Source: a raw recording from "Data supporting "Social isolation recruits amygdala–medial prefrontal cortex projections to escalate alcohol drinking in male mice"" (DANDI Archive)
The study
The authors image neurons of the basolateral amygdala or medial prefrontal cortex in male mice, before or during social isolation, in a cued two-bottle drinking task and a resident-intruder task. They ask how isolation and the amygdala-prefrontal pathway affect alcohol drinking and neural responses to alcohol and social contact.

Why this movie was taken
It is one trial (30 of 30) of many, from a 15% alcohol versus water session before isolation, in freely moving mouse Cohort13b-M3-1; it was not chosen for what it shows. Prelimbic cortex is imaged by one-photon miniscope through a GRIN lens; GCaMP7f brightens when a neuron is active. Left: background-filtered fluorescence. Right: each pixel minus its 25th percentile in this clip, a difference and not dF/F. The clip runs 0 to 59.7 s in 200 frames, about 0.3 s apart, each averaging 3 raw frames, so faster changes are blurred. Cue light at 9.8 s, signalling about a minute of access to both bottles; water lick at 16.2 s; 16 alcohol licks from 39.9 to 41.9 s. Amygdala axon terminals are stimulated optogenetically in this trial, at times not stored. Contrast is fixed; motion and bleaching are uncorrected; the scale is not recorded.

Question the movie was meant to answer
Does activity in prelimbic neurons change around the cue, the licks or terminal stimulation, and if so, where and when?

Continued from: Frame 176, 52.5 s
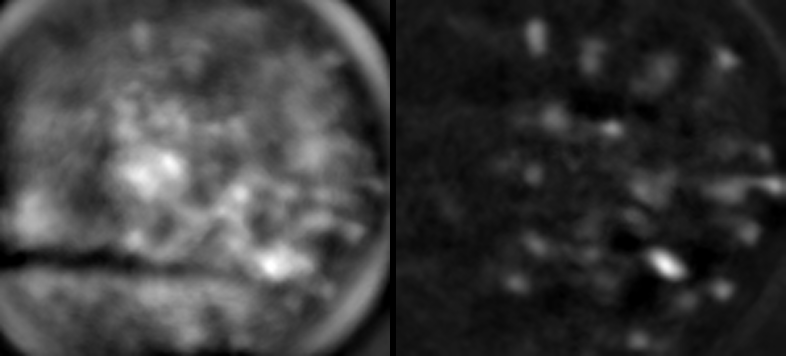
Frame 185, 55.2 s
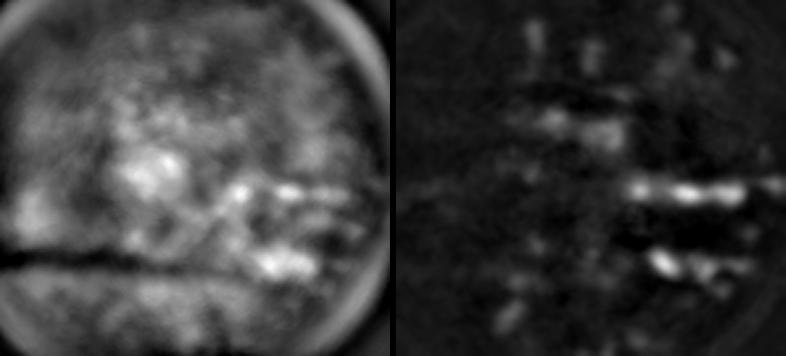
The prelimbic network spreads activity from one dominant neuron to a row of sources toward the lens edge, 10.6 to 13.3 s after the last alcohol lick. The elongated neuron stays near the display limit until about 54.3 s, then eases, so its firing probably tapers after several seconds. In the row, the outer source strengthens first. A middle one emerges by 54.0 s and is the brightest by 55.2 s, as the hazy inner source becomes compact. The middle member sits where the strongest pre-cue neuron was at 8.4 s, and the elongated neuron where the vessel-end cell peaked at 9.0 s. Two members of the pre-cue group are therefore probably active together again. The separate peaks suggest neighbouring cells sharing input or exciting one another.

Smaller sources join beside the elongated neuron, a central source broadens, and an oblique one appears beyond the vessel by 54.6 s.

A dark vessel band and rim arc between 54.0 and 54.6 s indicate tissue shift, but the row strengthens after they fade and brightens in the filtered view, favouring real firing. With no recorded lick, movement, terminal stimulation or ongoing turnover remain candidates.

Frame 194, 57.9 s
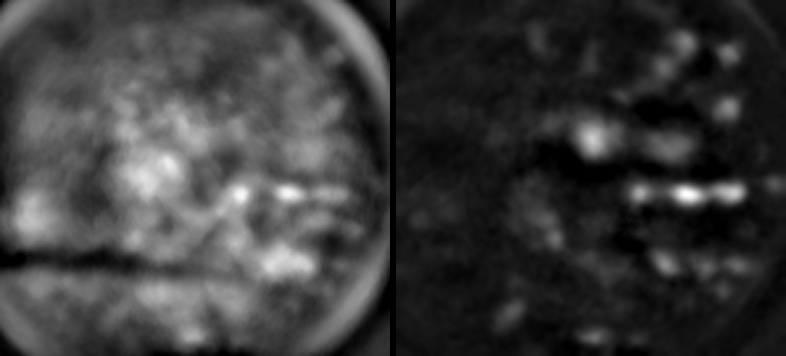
The prelimbic network sustains firing in the row toward the lens edge while recruiting a central cell, 13.3 to 16 s after the last alcohol lick. The row's middle member stays near the display limit and its outer neighbour remains strong, implying continued spiking. The inner one eases after about 56.4 s, which favours separate cells over a single process. The elongated neuron near the vessel's end keeps dimming.

In the centre, a compact source emerges within the broad one between 56.4 and 57.0 s, then eases, as expected if one cell there fires a strong burst. A hazier neighbour, probably deeper, and a compact cell near the lens rim are faint by 57.0 s and still rising at 57.9 s. A small source at the margin beyond the vessel also brightens in both views.

The dark gap below the central cell deepens as that cell peaks, fitting a background-filter effect rather than inhibition. Without a lick, movement, stimulation or ongoing turnover could drive this recruitment.

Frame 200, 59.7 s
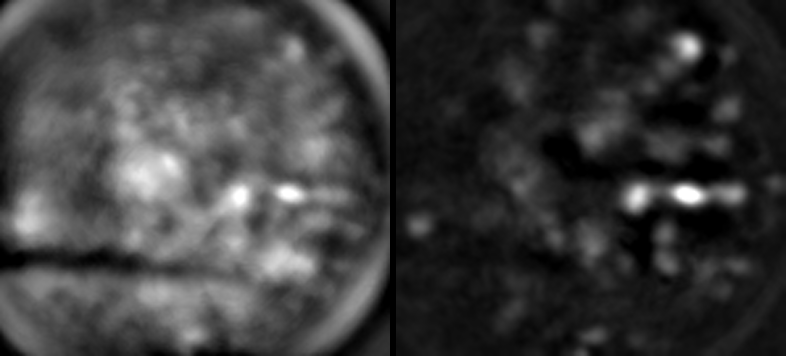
The prelimbic network keeps firing in the row toward the lens edge while activity moves within it, 16 to 17.8 s after the last alcohol lick. The middle member stays at the display limit, the outer one eases, and the inner one brightens again from about 58.8 s. These opposite courses strengthen the case for separate cells. The inner source also lengthens obliquely, probably as a touching cell or dendrite joins in.

The central cell and its hazier neighbour dim steadily, consistent with tapering firing. A compact cell near the lens rim strengthens to 59.7 s in both views, favouring real firing. A far quieter-side spot rises around 58.5 s at the site that lit near 20.1 s, by much more than the slight displacement could produce, so the same cell is probably active again. The gap flanking the central cell stays dark as that cell dims, but other sources around it are bright, so summed shadows from the background filter could still explain it.

The trial thus ends in continued turnover that includes cells seen earlier. Some changes coincide with the cue or licks, but one trial with untimed stimulation cannot assign causes.

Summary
Prelimbic neurons form recurrent circuits that receive amygdala input, and GCaMP7f reports their spiking with a decay that outlasts it. Throughout this minute, a small, changing subset of cells was active, mostly on one side of the field. Cells were already active at 0 s, and one neuron climbed to the display limit by about 8.4 s, before the 9.8 s cue. Others joined from 10.2 to 12 s, then declined as a different neuron rose before the 16.2 s water lick and peaked near 17 s. At 27 to 29.7 s, much of the cue-period group returned without a cue, followed by a slow build-up beside the vessel to 33.6 s. Around the alcohol bout (39.9 to 41.9 s), one compact neuron rose from 39.3 s and another peaked near 43.5 s. From 51 s, two pre-cue neurons probably fired again, one near the vessel's end and one within a row toward the lens edge that stayed active to 59.7 s. Staggered rises with slower falls fit firing that passes among cells and sometimes returns to them. Whole-field displacement stayed near or below 6% of a cell width, enough for faint vessel-side streaks but not for the bright compact sources; local or focal shifts were not excluded.

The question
Partly. Activity in individual neurons changes around the cue and licks, but this trial does not show that these events cause it. After the cue, new cells brighten between the field centre and the lens edge (10.2 to 12.0 s), yet the pattern changes across the cue no more than across a typical 3 s step. The water-period neuron rises before the lick (from 14.1 s), pauses, then climbs steeply from 16.2 s. Around alcohol, a central neuron starts before the first lick (39.3 to 42.3 s), a small cell near the vessel's end brightens after it (by 40.5 s), and another central neuron peaks after the bout. Comparable recruitment occurs without cue or lick at 3 to 9, 27 and 52 to 59.7 s. The stimulation question is unanswered because its times are missing. An unstimulated trial in another mouse shows similar turnover and recurrence, so neither requires stimulation.

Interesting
1. Groups recur. Four sites active around the cue relight together at 27 to 29.7 s in a different order, making these the two most alike patterns more than 15 s apart. Two pre-cue sites also return at 52 to 59.7 s. These ensembles may track movement, position or internal state, not the cue itself. I am fairly sure of the shared sites, less of cell identity or cause. Source extraction with behavioural video across all 30 trials would test this.

2. Adjacent cells often peak in turn (9 to 12 s, 30 to 38 s and 53 to 59.7 s), and the vessel-end pair reverses its order at 51 s. This favours differently timed inputs over a fixed chain, though local excitation remains possible. I am fairly sure of the staggered peaks, unsure of their cause. Testing for repeated order across trials against time-shuffled data, then stimulating single cells under two-photon imaging, would help.

3. Dark gaps flank active cells. Most of the bright cells examined have a shallow dark ring beyond their edge, often about a tenth of the cell's own rise, which is enough to reach black in this display. Filtering is therefore the likeliest cause, and my confidence in local inhibition is low. Unfiltered, motion-corrected dF/F and interneuron imaging or silencing would separate these.

